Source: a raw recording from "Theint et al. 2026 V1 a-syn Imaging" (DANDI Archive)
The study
Lewy body dementias involve alpha-synuclein aggregates in cortical neurons and impaired visual perception. The authors inject primary visual cortex (V1) of Thy1-jRGECO1a mice with alpha-synuclein pre-formed fibrils, which seed aggregates, or a control solution, and image the awake mice through a cranial window over the following months.

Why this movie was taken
It is one of many recordings collected to compare spontaneous and visually evoked activity. This one is mouse 408, awake and head-fixed before a black screen, 1 month after injection; the file does not say which injection. No visual stimulus is listed. Two-photon imaging of upper-layer V1 shows jRGECO1a, a calcium indicator that brightens when neurons and their processes fire; it does not report aggregates. Left: fluorescence, fixed contrast. Right: same field, dF/F above each pixel's 30th percentile, 0% black to +93% white, smoothed; faint flickering grain is photon noise. The clip is 0 to 59.6 s, 150 frames about 0.4 s apart, each averaging 4 raw frames (10 Hz), excerpted from 3000 raw frames. Frames were rigidly aligned; motion in depth remains and bleaching is uncorrected. Pixels are 1.1 µm; orientation may be rotated or mirrored. The excerpt was not chosen for its content and may be uneventful.

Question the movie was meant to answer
Which neurons and processes are active without a visual stimulus, how often, and are any active together?

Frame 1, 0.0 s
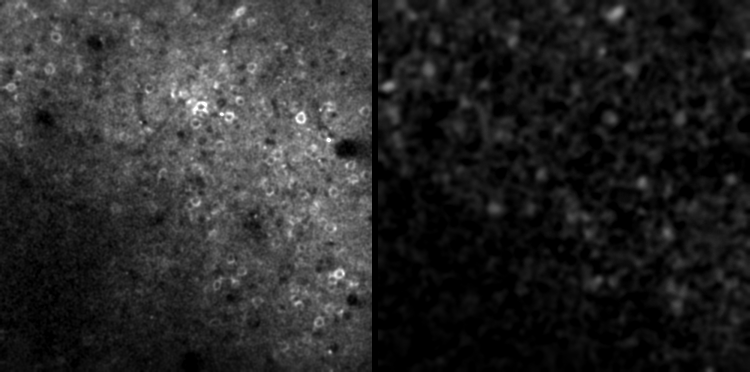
Excitatory neurons of upper-layer V1, mostly pyramidal cells given the Thy1 promoter, fill this field. Many somata appear as rings because jRGECO1a sits in the cytoplasm and is largely kept out of the nucleus. The haze between them is neuropil, the unresolved mesh of dendrites and axons, and the larger dark gaps are probably blood vessels, which lack indicator. When a neuron spikes, voltage-gated channels admit calcium, which binds jRGECO1a and brightens it within tens of milliseconds. In V1 of Thy1-jRGECO1a mice the signal halves in only about 110–180 ms (under anaesthesia; PMC6181368), so a brief burst should lose most of its signal within one or two of these frames. With only a black screen, firing should come mainly from recurrent cortical input, thalamic drive and arousal or movement. The recording tests how often cells fire this way, and whether they fire together.

At this moment the network is mostly quiet. A few scattered, soma-sized spots and one elongated structure at the field's edge rise modestly above baseline, with no strong or field-wide event. One frame cannot separate weak transients from noise. The brightest resting rings barely register in dF/F, so their brightness probably reflects expression or steady calcium rather than a current burst. The dim corner may be poorly expressing or optically shadowed, so silence there is uninformative.

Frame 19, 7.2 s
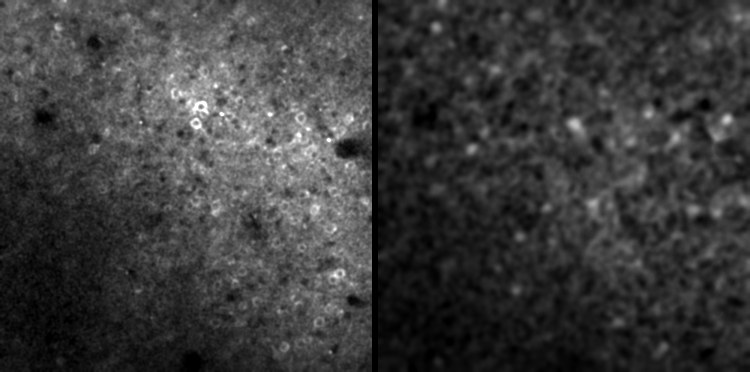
Single neurons fire sparsely and mostly in turn, against a neuropil signal that waxes and wanes across the field, after one early moment of shared activity. At 0.4 s neuropil rose and about six separated sources were strong together, among them a soma right of centre, one near the small lower presumed vessel and the elongated structure at the edge. By 0.8 s neuropil was at baseline and most of that group had faded, while the edge structure stayed near its peak and a soma in the central cluster joined. Strong single transients followed: a soma beside the central cluster at 1.6 s, and one well below the large presumed vessel at 2.4 s that was nearly back by 2.8 s, as expected for a short burst. A different cell, just below that vessel, brightened at 6.0–6.4 s.

By 7.2 s the neuropil has risen broadly, by roughly 15%, along with several spots, including a soma in the central cluster. Such a rise could be shared synaptic and axonal activity, perhaps during arousal or movement. Rings that appear or vanish need not have moved, because a firing cell's ring brightens and the edge structure is simply quiet again after its activity at 4.4–4.8 s. A small shift in depth still cannot be excluded, so these rises alone do not prove synchronous firing.

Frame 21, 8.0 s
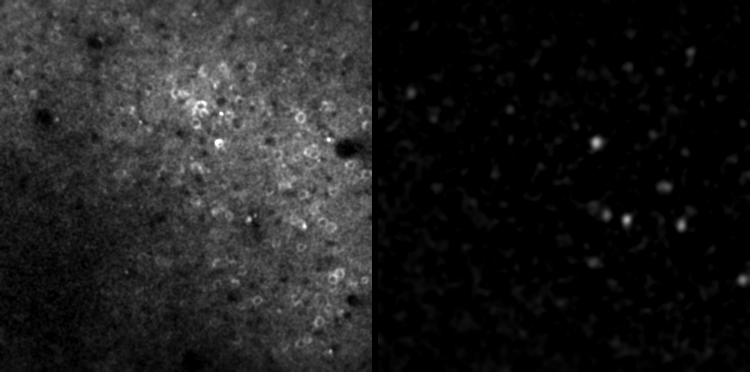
The broad neuropil rise ends here: it is still clear but lower at 7.6 s and falls to or below baseline across nearly the whole field by 8.0 s, leaving a few soma-sized spots. Shared synaptic and axonal input has probably subsided, with calcium extrusion and fast jRGECO1a unbinding clearing the signal. The small persistent puncta keep their brightness through the fall, which argues against a general loss of light or focus, though a small movement in depth remains possible.

The bright soma in the central cluster stayed up through 7.6 s, then almost vanished, as after a burst. By 8.0 s a compact bright body had appeared just beyond it, a second, smaller one in the smaller dark gap near the field's centre, and a third to the right. These may be neurons bursting together just as the wider input ebbs, or bright somata and processes entering the plane. None stood out at 7.6 s, so their simultaneous appearance does not establish an ensemble; repeated co-activation in a stable plane would.

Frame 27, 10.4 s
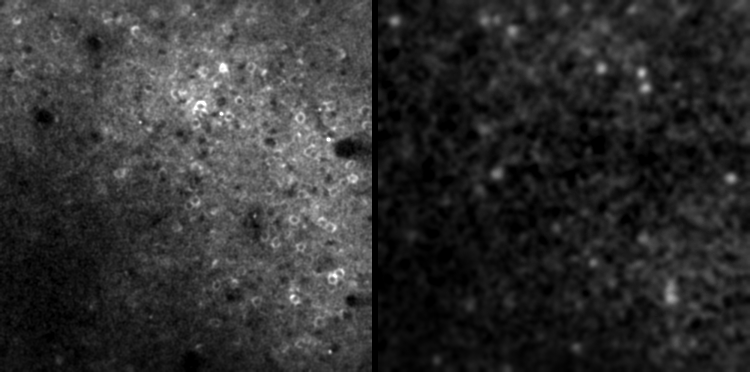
One neuron just below the large presumed vessel now gives the clearest sustained response so far. It rises at 8.4 s, is strong by 8.8 s, stays high through 10.0 s with a small dip, and is fading at 10.4 s. It is the same cell that answered briefly at 6.0–6.4 s, so it is already a repeated responder. Because jRGECO1a clears much faster than this, the cell probably fired repeatedly, keeping calcium entry ahead of extrusion. It held its position and outlasted changes elsewhere, so spiking is more likely than movement in depth.

The compact body beyond the central cluster faded progressively from 8.4 to 9.2 s, which favours a decaying train of spikes. Its companion in the smaller dark gap was still up at 8.4 s and gone by 8.8 s, and the third body was gone by 8.4 s, so the three did not share one time course. Another soma brightened at 9.6 s, dropped at 10.0 s and partly returned, which could be renewed firing.

Neuropil rises broadly again at 10.0–10.4 s as the sustained cell declines, so that cell was not simply following it. Several new spots join at 10.4 s, perhaps through shared input, though a small depth shift is hard to rule out.

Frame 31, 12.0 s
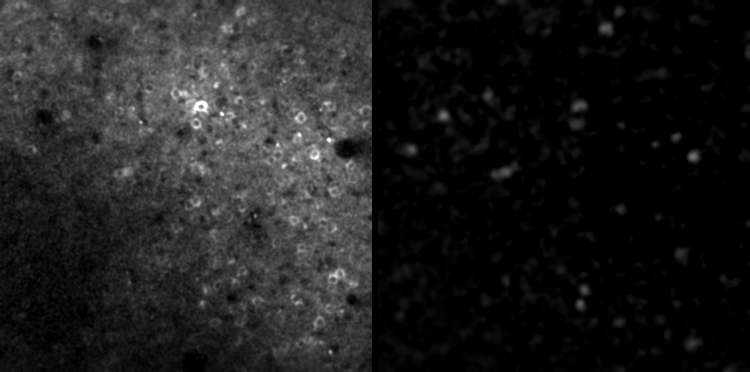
The network swings through another fall, brief rise and fall, and the rise brings the most nearly simultaneous group of bright sources since 0.4 s. Neuropil declines from 10.4 to 10.8 s, stays low at 11.2 s, rises broadly at 11.6 s and drops below baseline over most of the field by 12.0 s. At 11.6 s three widely separated sources become intense, and a fourth, lower one is clearly up. The one at the field's edge, previously active at 0.4–0.8 and 4.4–4.8 s, was already up at 11.2 s; the others appeared within essentially one frame. All four fall to roughly a quarter of their peak by 12.0 s, still in place, which is the fast clearance expected after short bursts.

Shared recurrent or arousal-related drive could produce this group. The matched rise and in-place decay favour firing over movement in depth, though movement is not excluded. Another central soma was faint at 11.2 s and brighter at 11.6 s, then faded, while a cell near the large presumed vessel brightened only at 12.0 s, so activity is not uniformly synchronous. Recurrence of this group would be needed to call it an ensemble.

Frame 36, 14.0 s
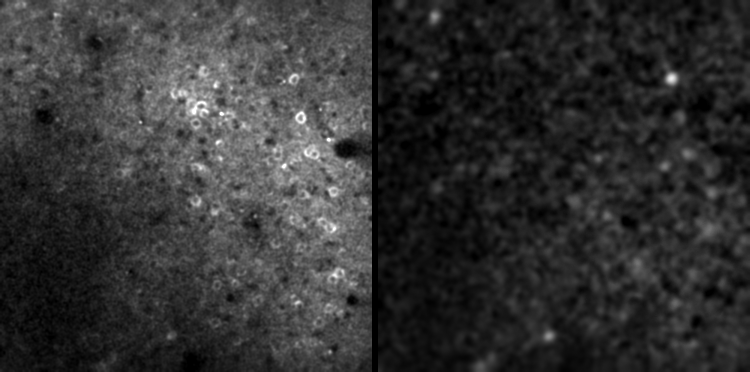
Neuropil activity swings up again, but only after a quiet second. It stays below baseline in most places at 12.4–12.8 s, rises broadly by 13.2 s and is highest at 14.0 s, most strongly toward the better-expressing side. That is sustained enough to fit shared input, perhaps with arousal.

Individual neurons do not simply follow it. The cell near the large presumed vessel is still up at 12.4 s and gone by 12.8 s, as after a short burst. The compact body below the central cluster, the one that rose at 8.0 s, is up again at 12.8 s, before the neuropil, and lasts through 13.6 s. Two somata are strong together at 13.6 s: one, above the cluster, was already up at 13.2 s and falls to a weak trace by 14.0 s, while the other holds its signal through 14.0 s, probably through continued firing. The second one's ring newly became visible, as a firing cell's cytoplasm would, although entry into the plane could look similar. One overlapping frame does not make them an ensemble.

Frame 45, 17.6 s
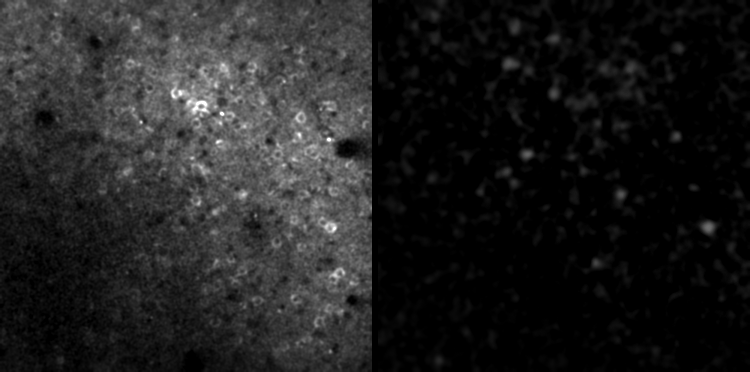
Individual neurons keep firing in changing combinations while neuropil drops at 14.4 s and stays mostly low, with a modest rise at 15.6–16.0 s and its lowest level at 17.6 s. The soma that was strongest at 14.0 s falls to about a third by 14.4 s and is gone by 14.8 s, an ordinary decay once firing stops.

At 15.6 s three separated sources stand out together: a soma near the field's edge, another upper soma farther right and one below centre. By 16.0 s the upper right one has weakened, a soma left of centre has joined, and the edge and lower ones persist. The left and lower ones then decline through 16.4 s, as after short bursts. The edge soma dips, then peaks again at 16.8 s, probably through renewed firing.

At 16.8 s its partners differ: a central-cluster soma and the cell below the large presumed vessel, the one that gave the transient at 2.4 s. That cell was also up at 15.2 s, low at 16.0 s, then rose from 16.4 s and remains active now. Its ring stayed visible, favouring repeated spiking. Changing partners suggest loose overlap, not a fixed ensemble.

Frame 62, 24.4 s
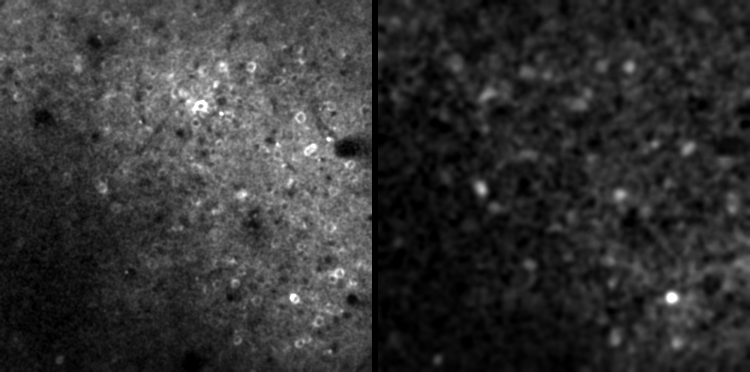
Spontaneous firing stays sparse, but one pair of sources keeps returning together. The cell below the large presumed vessel is quiet by 18.0 s. At 18.4 s a soma at the field's far edge and one beside the large vessel brighten while neuropil is low.

At 20.0 s three separated sources are bright together: the far-edge soma, the compact body just below the central cluster and the small body in the smaller dark gap. The last two are up together through 19.6–20.4 s, down at 20.8 s, and up again at 22.0–22.8 s. They also rose together at 8.0–8.4 s, each time with neuropil low. Such repeated pairing fits shared input. The dark, unlabelled structures around them barely change when the pair is up, so a large depth shift is unlikely; a slight one could still bring both compact bodies into view.

The strongest soma of the interval lies near the small lower presumed vessel. It is already intense at 24.0 s, while neuropil is still low, and peaks at 24.4 s as neuropil and several other cells rise. It therefore led the broad rise rather than following it. Shared arousal-related drive could explain the later recruitment.

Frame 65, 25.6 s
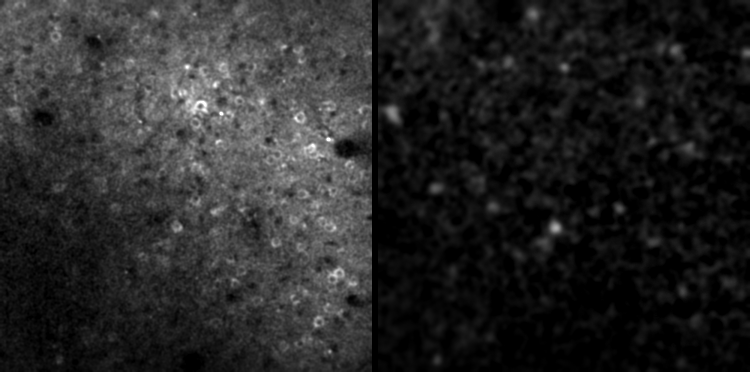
The active network is subsiding, and different neurons take over as neuropil falls from 24.4 s to near or below baseline by 25.2 s, staying low over most of the field at 25.6 s. The strongest soma, near the small lower presumed vessel, drops to about a third of its peak by 24.8 s and is nearly gone by 25.2 s. That is the clearance expected for jRGECO1a in this mouse line once firing stops, so its fading ring needs no movement in depth.

A soma left of centre fades more gradually over 24.4–25.2 s, as if its firing tailed off. The cell beside the large presumed vessel instead builds from 24.0 s and peaks at 24.8 s, after neuropil has begun to fall, then drops sharply, so the 24.4 s group did not share one time course.

Another soma near the centre is up at 25.2 s and stronger at 25.6 s despite low neuropil. It was also up at 23.2–23.6 s and low between, so repeated firing independent of the shared signal is likely.

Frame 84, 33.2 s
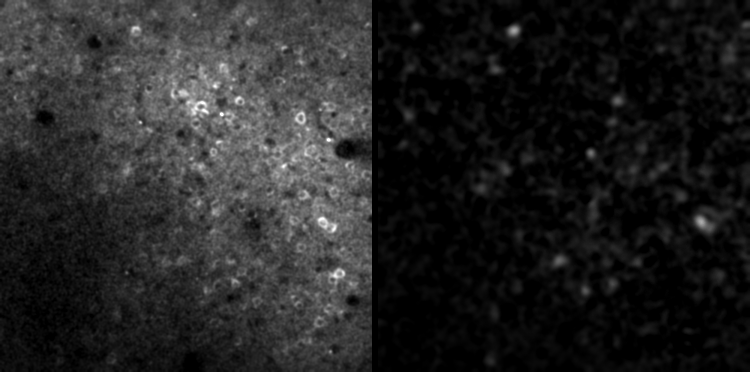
Neurons keep taking turns, and one gives a very strong response. A compact body just above the central cluster is faintly up at 27.2–27.6 s, saturates both views at 28.0 s, is still strong at 28.4 s and is gone by 29.2 s. That build-up and decay in place fit an intense burst flooding a small soma with calcium; a structure merely passing through the plane is less likely.

The active set mostly differs from moment to moment: separated edge, cluster and right-of-centre somata at 29.6 s, then several tiny neighbouring spots beside the smaller dark gap at 30.8 s, perhaps processes or parts of somata. A soma beside that gap stays up from 30.4 to 31.6 s, probably through repeated spiking. One combination does return: the compact body below the cluster and the small body in the dark gap rise together, weakly, at 26.0 and 29.2 s, as they did at 20.0 and 22.0 s.

Neuropil sinks at 32.0 s and reaches its lowest level so far at 32.4 s, while a soma just below the cluster is still active at 32.0 s. Shared input has probably ebbed. By 33.2 s neuropil partly recovers, and one of two adjoining somata on the right brightens.

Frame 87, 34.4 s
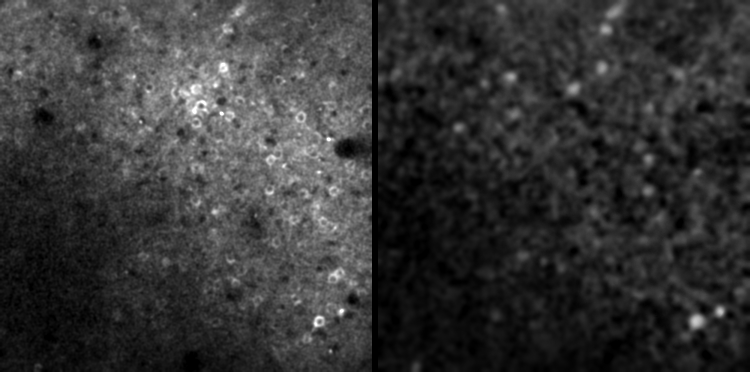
Upper-layer neuropil climbs stepwise while individual neurons still take turns: it is up at 33.6 s, holds near that level at 34.0 s and is highest at 34.4 s. The adjoining pair active at 33.2 s is silent by 33.6 s, as neuropil rises. Fast jRGECO1a clearance can account for that loss, so the pair most likely fired briefly and stopped, independently of the shared signal.

Two cells, one between the central cluster and the large presumed vessel and the other below the cluster, rise together from faint signals at 33.2 s, peak at 33.6 s and fade by 34.0 s. That shared course fits brief shared drive, though one overlap proves nothing.

A soma near the small lower presumed vessel is faintly up at 34.0 s and strong at 34.4 s. Its ring was already visible at 33.2 s, favouring a building burst. A compact neighbour joins only at 34.4 s, when the elongated structure at the edge, active several times before, also brightens. Arousal-related input could raise them all, although no behavioural record here tests that.

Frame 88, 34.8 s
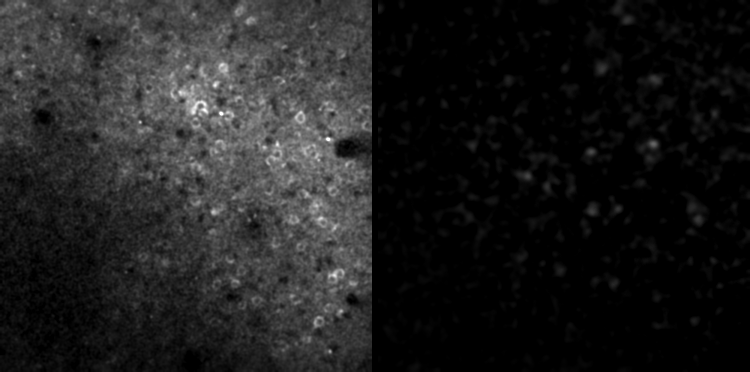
The broad activity ends abruptly: neuropil drops from its recent peak to at or below baseline across nearly the whole field within 0.4 s, about 16% of total fluorescence. Shared synaptic drive has probably stopped. jRGECO1a clears fast enough in this line for most of that loss, and the small persistent puncta, which do not respond to calcium, keep their brightness, so a general loss of light or focus does not explain it. A slight movement in depth remains possible.

The strong soma near the small lower presumed vessel falls to about a quarter of its 34.4 s signal, as a burst should on clearing, and its compact neighbour and the elongated edge structure have largely faded. A soma just above the cluster keeps its ring and a weak residual signal, another match for calcium clearing after firing.

A few other soma-sized sources, beside the large presumed vessel and near the centre, are modestly up against the low neuropil. They may be firing independently of the shared signal.

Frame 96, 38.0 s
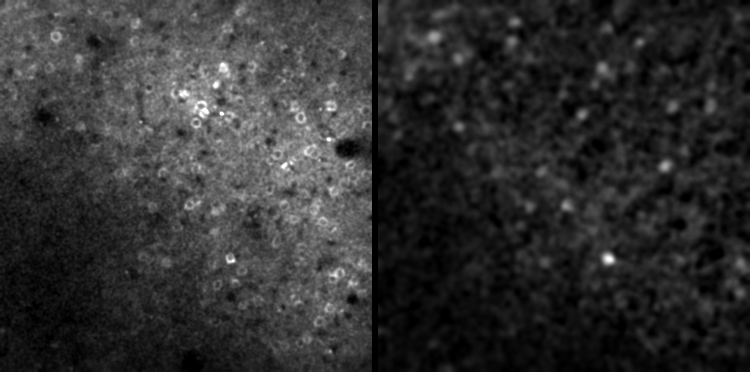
Neurons on the better-expressing side fire in a staggered group, then activity passes to other cells. Two lower somata brighten at 35.6 s, one of them the cell near the small lower presumed vessel that was strong at 24.0–24.4 s. Both stay up at 36.0 s, as neuropil recovers, when two more stand out nearer the field's edge. By 36.4 s neuropil has fallen; the two late ones keep nearly half their signal while the first two are nearly gone. Shared input could recruit them, but the order of rise and decay differs, and the group does not recur by 38.0 s.

The soma beside the smaller dark gap that fired at 30.4–31.6 s is up at 36.0 s, peaks at 36.4 s against falling neuropil and fades through 36.8 s. That independent, repeated course favours its own firing.

At 38.0 s neuropil rises again and a soma in the lower centre becomes strongest. Its ring was already faintly visible at 34.8 s, so a burst is plausible. A cell between the cluster and the large presumed vessel has built from a faint signal at 37.6 s, and several upper rings brighten with it, as shared drive could produce.

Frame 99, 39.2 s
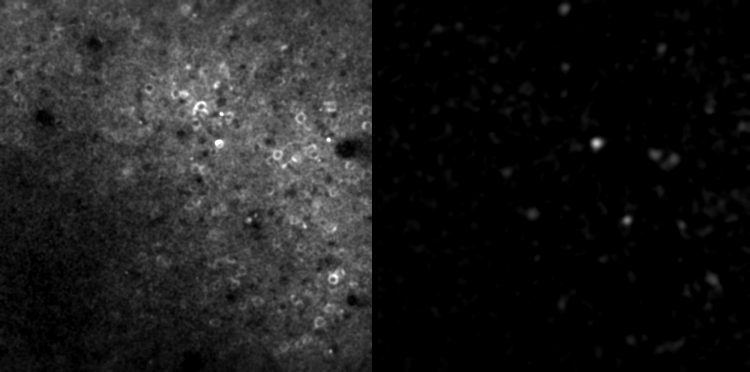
Neurons fire one after another as the shared neuropil signal ebbs. Neuropil drops sharply from 38.0 to 38.4 s, lingers slightly on the lower side at 38.8 s and falls below baseline almost everywhere by 39.2 s.

Two neurons give well-supported bursts. One beside the large presumed vessel peaks at 38.4 s and leaves a weak trace at 38.8 s; another just above that vessel, weakly up at 37.6–38.0 s, peaks at 38.8 s and is nearly back at 39.2 s. Both rings were already visible at 38.0 s and remain in place, so brief spiking followed by calcium clearance fits better than entry into the plane. Their staggered peaks argue against one shared event. A soma at the far edge is also strong at 38.4 s.

The lower-centre soma falls to about a fifth of its 38.0 s signal by 38.4 s, as a short burst should. By 39.2 s, with neuropil low, the compact body below the central cluster is strongest and the small body in the smaller dark gap is up with it. This pair has now risen together at 8.0, 20.0, 22.0, 26.0, 29.2 and 39.2 s, which makes it the best candidate so far for repeated co-activity, unless a slight depth shift brings both into view.

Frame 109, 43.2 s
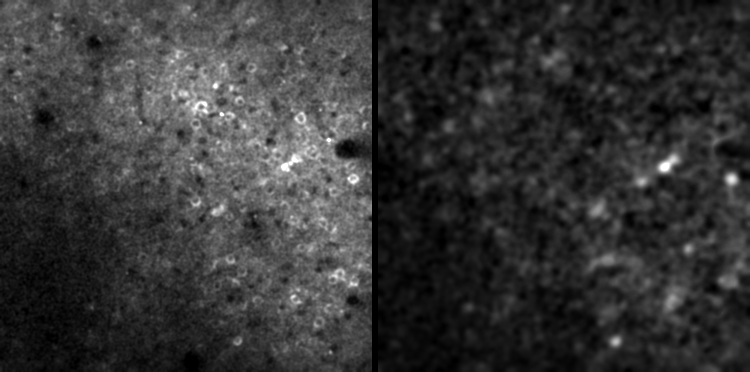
Neurons keep taking turns, punctuated by two moments of wider activity. At 39.6 s neuropil rises and at least six separated sources are bright at once, including the compact body below the central cluster, a soma beneath it, two somata between cluster and large presumed vessel, and the cell just below that vessel. Nearly all have faded by 40.0 s, as after short bursts. Neuropil falls below baseline at 40.4 s, returns at 41.2 s and is highest at 43.2 s.

Two neighbouring lower somata are up at 40.0 s and persist at 40.4 s despite the neuropil drop, so shared haze does not explain their signal. By 41.2 s they have gone quiet and another close pair, near the field's upper edge, brightens. At 41.6 s the far-edge soma and the cell just below the large vessel respond together. One of the two lower somata returns at 42.4 s without its neighbour, arguing against a fixed pair.

At 43.2 s two adjoining compact bodies between the cluster and the large vessel become intense. The brighter one was already faintly up at 42.4–42.8 s, favouring a building burst. The cell just below that vessel, rising from 42.8 s, joins them, possibly through arousal-related drive.

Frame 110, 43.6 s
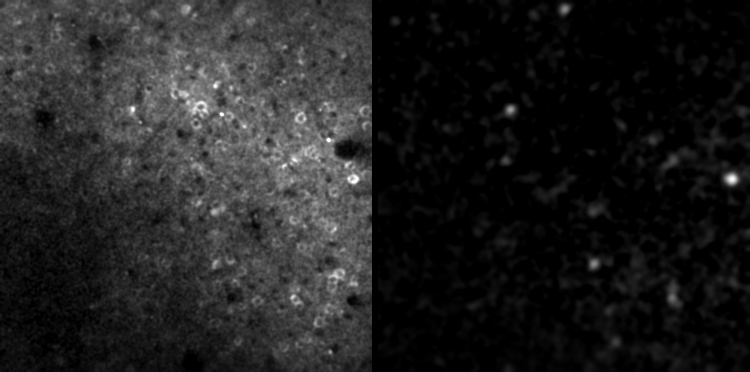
One neuron, just below the large presumed vessel, keeps responding while the shared signal collapses. Its dF/F rises slightly as neuropil falls to or below baseline almost everywhere within 0.4 s, and its ring holds its place. Continued spiking therefore explains it better than neuropil haze. It is the cell that stayed active at 8.4–10.0 s and fired at 6.0–6.4, 39.6 and 41.6 s, which makes it one of the most repeatedly active neurons here. The cell active around 15–17 s is a different one, about 60 µm away.

The two intense adjoining bodies shrink to a faint trace, about a fifth of their signal. With jRGECO1a halving in well under 0.2 s in this line, that is what a burst should do when firing stops. The small persistent puncta stay bright, so the field has not simply left focus.

Three separated sources, left of the cluster, at the upper edge and in the lower centre, now stand out moderately. They may be firing independently of neuropil; one shared frame does not make them an ensemble.

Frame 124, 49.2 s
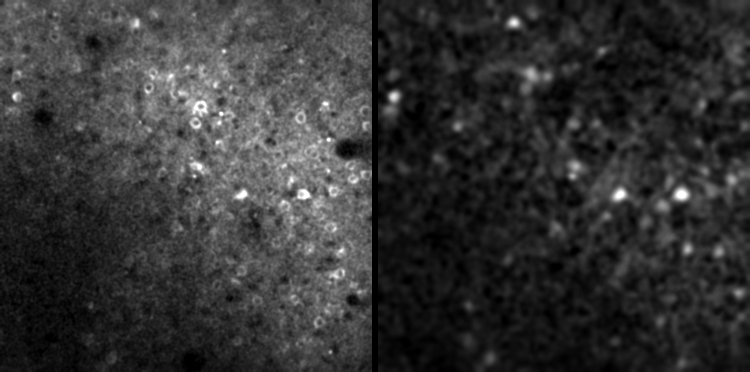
The neuron just below the large presumed vessel fires again, then the whole population starts to rouse. Its signal from 43.6 s is gone by 44.4 s; it is only faintly up at 45.6 s, strong at 46.0–46.4 s as neuropil drops below baseline, and quiet by 47.2 s. Peaking twice against falling or low neuropil points to its own spiking. Brief single responses elsewhere, near opposite edges at 44.4–44.8 s, keep the pattern asynchronous.

The far-edge soma is active in nearly every frame from 47.2 to 49.2 s while neuropil goes from very low to high and other cells change, so sustained or repeated firing is likely. The compact body below the central cluster, with a neighbour, is strong at 47.6–48.4 s and gone by 49.2 s, fitting a train of spikes.

At 49.2 s about ten sources are strong at once as neuropil jumps, against about two to four per frame just before. Two separated somata right of centre are the most intense, and a soma on the left joins them. The anatomy also begins to shift at this frame, so the mouse may be moving; arousal-related drive and movement in depth could both contribute.

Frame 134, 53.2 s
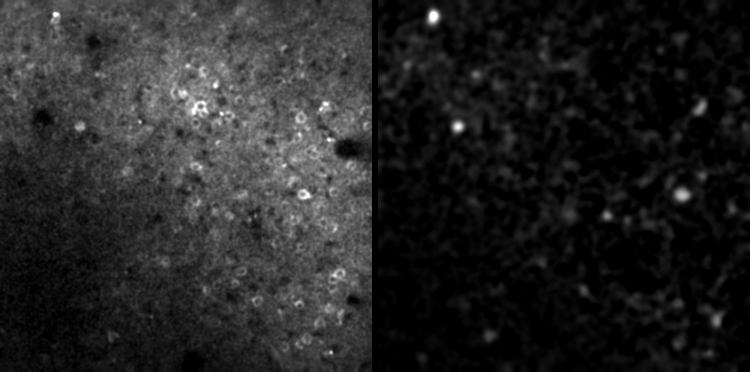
The population reaches its busiest state of the clip, in three surges separated by quieter moments. Neuropil and many somata rise at 49.6–50.0 s, fall by 50.4 s, rise again for a single frame at 51.6 s with more than twenty bright sources, surge once more at 52.8 s and drop by 53.2 s. Shared, perhaps arousal-related, input is the likeliest cause. The plane also moves: from 49.2 to about 51.2 s the surrounding anatomy changes and a dark branch beside the large presumed vessel comes into view, then stays. Depth therefore alters which cells are seen, but it does not explain one-frame surges after the shift.

Groups now repeat. The three sources intense together at 11.6 s, at the edge, on the left and below centre, are up together again at 51.6 s, the left one weakly, with a soma from the lower centre. The two somata right of centre that were intense at 49.2–49.6 s return together at 52.8 s, along with the left soma. By 53.2 s one of the pair persists and its partner has almost faded.

A neuron near the small lower presumed vessel peaks at 50.0 s and stays up through 51.6 s. A neighbour bursts at 51.6 s and declines over 52.0–52.8 s. The upper-edge body, strongest at 53.2 s, may partly have entered the plane.

